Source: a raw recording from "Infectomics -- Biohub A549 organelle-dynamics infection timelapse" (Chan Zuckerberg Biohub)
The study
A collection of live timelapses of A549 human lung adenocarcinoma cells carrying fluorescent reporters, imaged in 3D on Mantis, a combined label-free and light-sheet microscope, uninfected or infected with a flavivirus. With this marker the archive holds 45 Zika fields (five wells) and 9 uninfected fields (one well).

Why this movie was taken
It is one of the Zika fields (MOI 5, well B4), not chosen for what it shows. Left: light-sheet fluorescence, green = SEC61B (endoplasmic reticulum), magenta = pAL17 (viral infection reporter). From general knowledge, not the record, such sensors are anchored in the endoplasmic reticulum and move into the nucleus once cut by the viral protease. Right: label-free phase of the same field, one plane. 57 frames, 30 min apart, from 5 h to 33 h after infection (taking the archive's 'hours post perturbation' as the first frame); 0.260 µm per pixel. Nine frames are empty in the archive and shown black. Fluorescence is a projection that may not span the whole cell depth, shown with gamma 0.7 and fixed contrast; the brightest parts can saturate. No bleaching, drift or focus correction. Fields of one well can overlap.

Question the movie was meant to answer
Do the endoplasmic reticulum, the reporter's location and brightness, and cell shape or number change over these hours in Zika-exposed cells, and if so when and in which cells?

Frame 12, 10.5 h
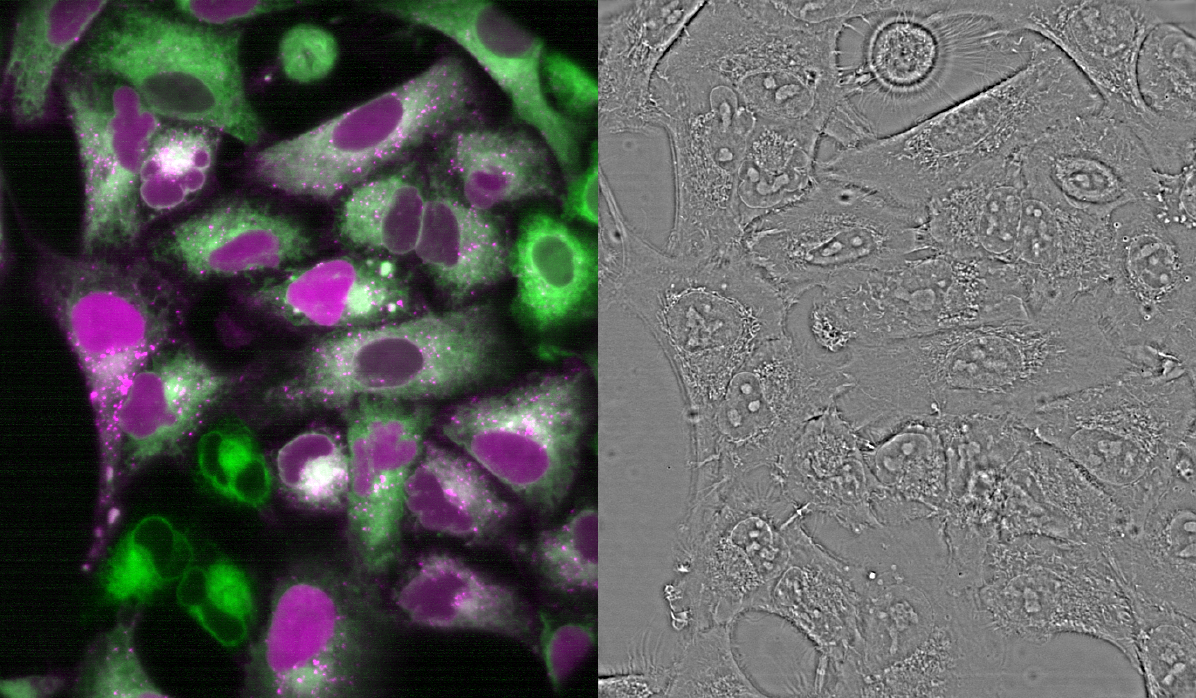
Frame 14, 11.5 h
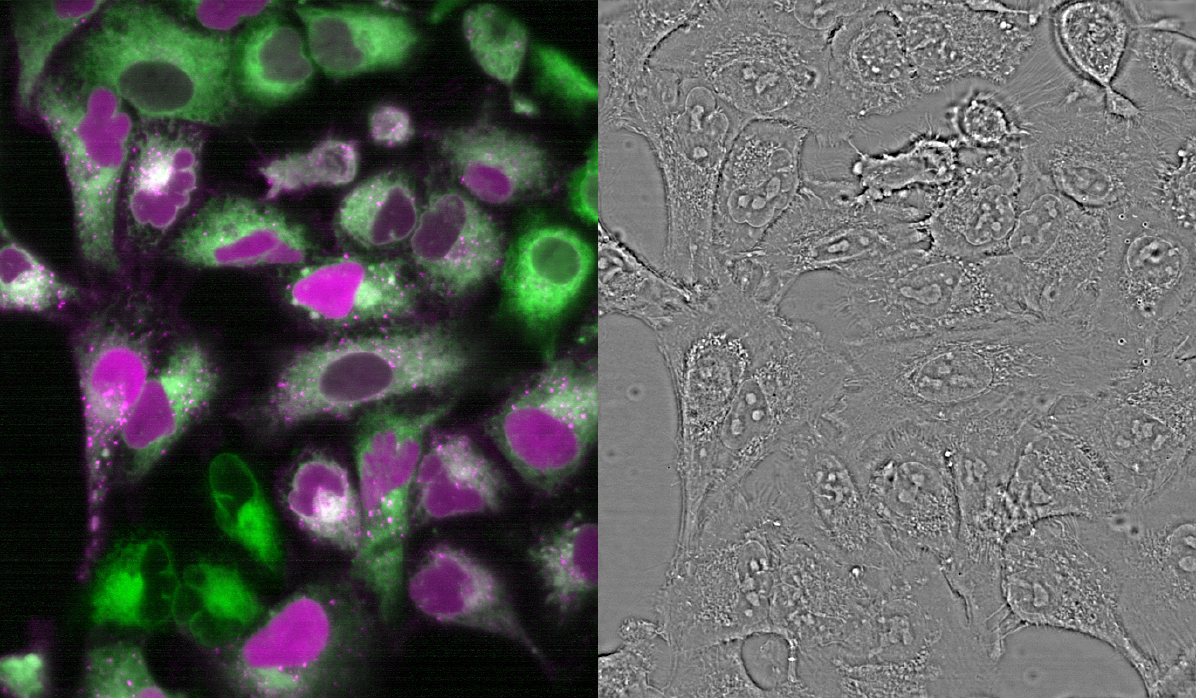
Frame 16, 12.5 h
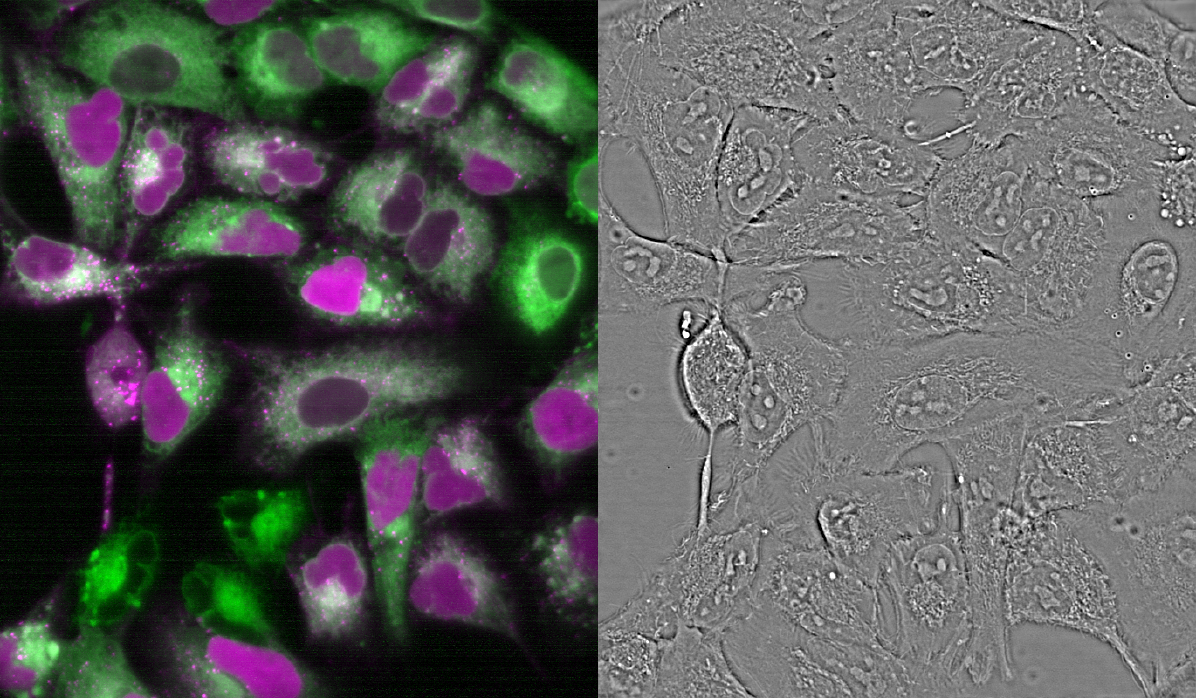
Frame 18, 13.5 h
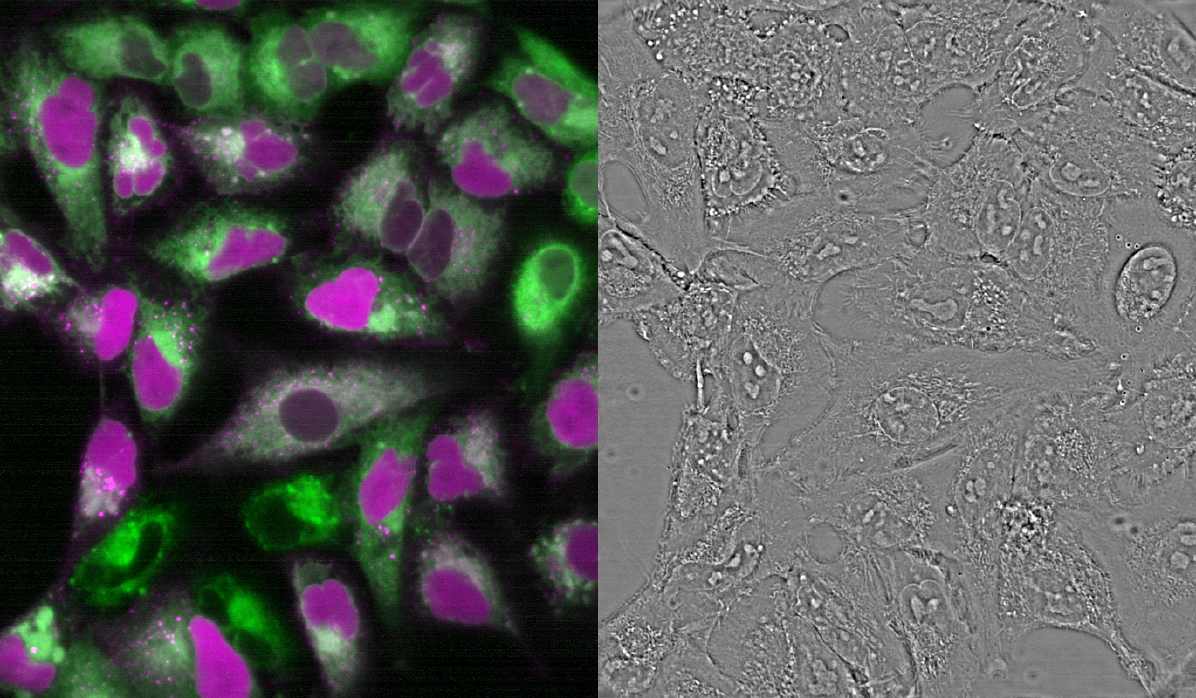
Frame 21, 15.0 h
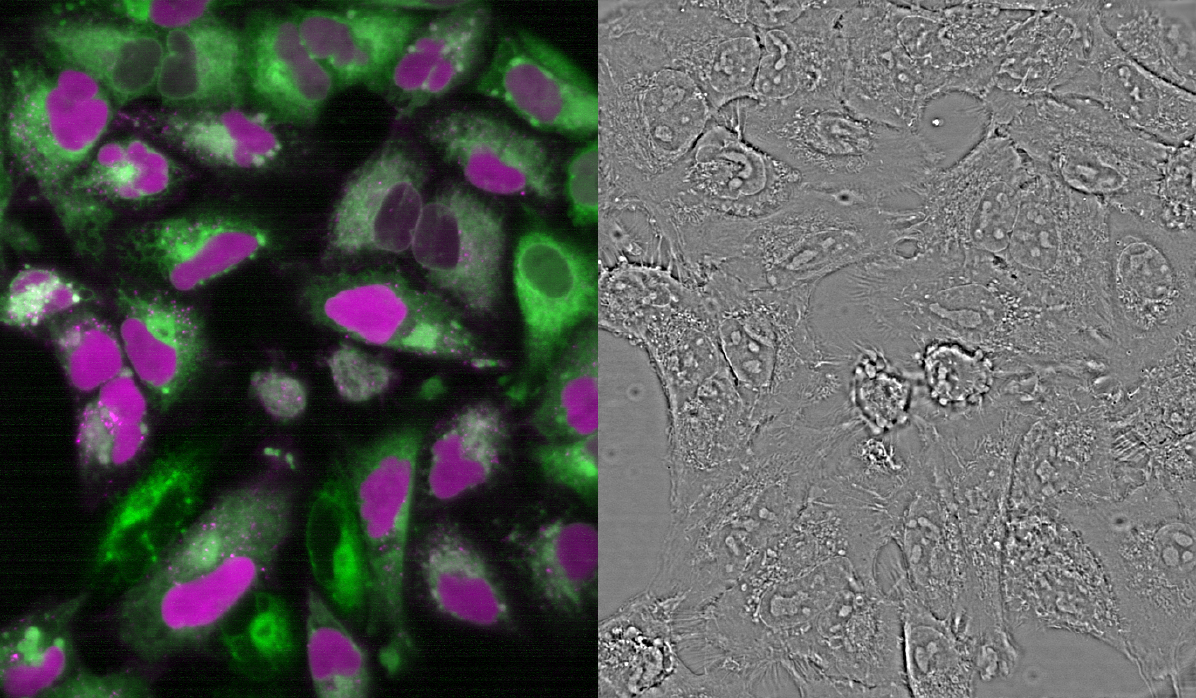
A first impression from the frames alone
The perinuclear mass loses pAL17 but keeps SEC61B, so the reporter seems to be cut in place. Seen: at 10.5 to 13 h the compact mass in the nuclear concavity is strong in both markers. By about 16 to 18.5 h it is still compact but almost purely SEC61B, while the nucleus beside it holds more pAL17. The neighbouring slow cells keep both markers mixed in their ER at these same hours, so field-wide fading does not explain it. Inference: the early mass is ER membrane carrying anchored reporter that the protease can reach, not a reporter aggregate or lysosome cluster, and it matures into the later SEC61B body. That would link an ambiguous early structure to a later candidate replication site and give a local readout of protease activity.

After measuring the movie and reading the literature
Infected cells' ER clump loses reporter, keeps SEC61B
In Zika-exposed wells, 22 of 30 automatically tracked compact patches of endoplasmic reticulum at least halved their viral-reporter signal relative to the ER marker within seven hours while staying compact, but the ER around them lost reporter about as often and as much, so cutting inside the patch is not shown.

The test the interpretation most needs came out against it. If the reporter were cut chiefly inside the perinuclear mass, the mass should empty before or further than the ER around it. Of 30 compact bodies tracked from 11.5 to 18.5 h in four Zika movies, the mass lost more in 10, the surrounding ring in 9, and 11 were similar. Reporter loss is a property of the cell's ER, not visibly of the mass.

The observation itself is sound. In the flower-nucleus cell the mass ratio fell from 1.02 to 0.24 between 10.5 and 17.5 h, with pAL17 96 to 21 and SEC61B 94 to 86, as nuclear pAL17 rose. The bright-nucleus cell fell from 0.68 to 0.33 by 18.5 h, although its nucleus peaked by about 12.5 h and then faded. Across the 30 bodies, 22 at least halved; 8 did not. These tracks are automatic and unchecked, and many starting peaks were lost. Early frames are clipped, so the start is approximate.

Controls are thin. Three uninfected bodies could be followed; none stayed compact and their ratios changed by only 7-16%. They come from two overlapping fields of one well. Two neighbours in the infected field kept their ratio, but a non-releasing cell in B2 dropped from 0.75 to 0.54, and uninfected ER as a whole drifted from 0.77 to 0.56, against 0.75 to 0.37 here. Part of the fall is therefore not viral.

An uninfected lobed-nucleus cell has a similar white mass that disperses. So an early white mass is not a sign of infection in itself; in the cells followed, lasting compactness plus deep reporter loss is what differs. The early mass is ER, but bright pAL17 puncta crowd it and fade with or without infection; removing them leaves the fall intact.

Seen: loss of pAL17 from persisting SEC61B bodies, with nuclear gain in the two named cells. Inferred: protease cleavage, exchange along continuous ER, and identity as a replication site; no viral protein or RNA is imaged. The projection cannot separate the mass from material above or below it; SEC61B sharpness stays flat, so general defocus is unlikely.

Nearest in print is FlavER (PMC9640912): anchored reporter moves to the nucleus as perinuclear ER brightens. ZIKV gathering ER into perinuclear replication compartments is also known (PMC10754076). What remains new is a per-body time course and count, a modest addition. A non-cleavable reporter, protease inhibition and photobleaching of the mass would settle the site of cutting.

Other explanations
1. Cutting preferentially inside the mass (local protease readout): about 0.1. For: in A and B, from about f20, mass ratios lie below the ring (A f26 0.27 v 0.55; B f25 0.32 v 0.52). Against: 10 v 9 v 11 count above; ring haze and puncta inflate ring ratios; uninfected bodies also sit below rings (0.50 v 0.60 at f7).

2. Bleaching, turnover or scaling as sole cause: about 0.05. For: ER pAL17 falls in uninfected fields too (19.2 to 12.9 and 18.5 to 12.5, f14-28; B4 17.4 to 9.1), and a B2 non-releaser dropped. Against: B4 neighbours flat, nuclei brighten, 3 uninfected bodies changed only by 7-16%.

3. Early mass is punctate (lysosome-like) pAL17 that disappears: contributes, not sufficient. Puncta fade in uninfected cells also; puncta-removed signal still falls.

4. The early mass is an ordinary juxtanuclear ER mass of lobed-nucleus cells, later stabilised by infection: about 0.5, compatible with the main explanation. One uninfected lobed cell has a white mass (f1-8, ratio about 1, clipped) that disperses by f12-20, SEC61B 98 to 50, ratio about 0.6.

5. New viral membrane replaces the old in place: not excluded at 30-min intervals.

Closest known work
Nearest: PMC9640912 (opened), FlavER: an ER-anchored NLS reporter released by flavivirus protease beside an ER marker. Time-lapse of DENV-infected U2OS shows nuclear translocation from about 8 h with perinuclear ER signal rising. Same: two-colour logic, reporter leaves ER, marker remains, perinuclear ER accumulates. Differs: DENV, U2OS; they quantify the nucleus and perinuclear ER; the passages read report no reporter/ER ratio within a tracked mass. Captions of its Figures 7-8 suggest the images may show this.

PMC10754076 (opened): live ZIKV-infected HeLa; ER clusters converge into perinuclear main replication compartments with NS proteins and dsRNA, rising from 16 hpi. Same: lasting compact perinuclear ER. Differs: no protease reporter; bodies arise from several clusters.

PMC7708840 (abstract only): ZIKV dense tubular matrix in central ER.

PMC11915877 (abstract only): JEV NS1 concentrates perinuclear ER before replication organelles form there.

PMC5850402 (abstract opening only): fluorescent cell system for imaging ZIKV.

Left as new: only the per-body reporter/ER-marker time course in tracked cells and the count showing that the surrounding ER is depleted alongside.

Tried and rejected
Detecting compact bodies frame by frame in uninfected fields gave few, unstable bodies (3-9 per frame, ratios 0.00-0.65, some pAL17-negative), so it is no firm control. A first tracking pass counted merged tracks more than once and its uninfected output was cut off; a check replaces it. Some hand-placed peripheral discs fell on dark background or a nuclear edge (A f16, f20; R f16, f20; several for the uninfected cell) and were discarded. Automatic nuclear masks were partial in some frames, so totals were not used. The uninfected disc after about f18 follows no distinct mass.

Could projection or averaging have produced it? Projection cannot assign pAL17 to the mass rather than to material above or below it, and may let nuclear haze in. Defocus is unlikely: SEC61B sharpness was flat in B4 (0.041 at f14, 0.047 at f28). pAL17 sharpness fell (0.054 to 0.030), but also in uninfected fields (0.061 to 0.038, 0.053 to 0.031). Early clipping hides the true starting ratio. Well A4 and two uninfected fields were not opened.

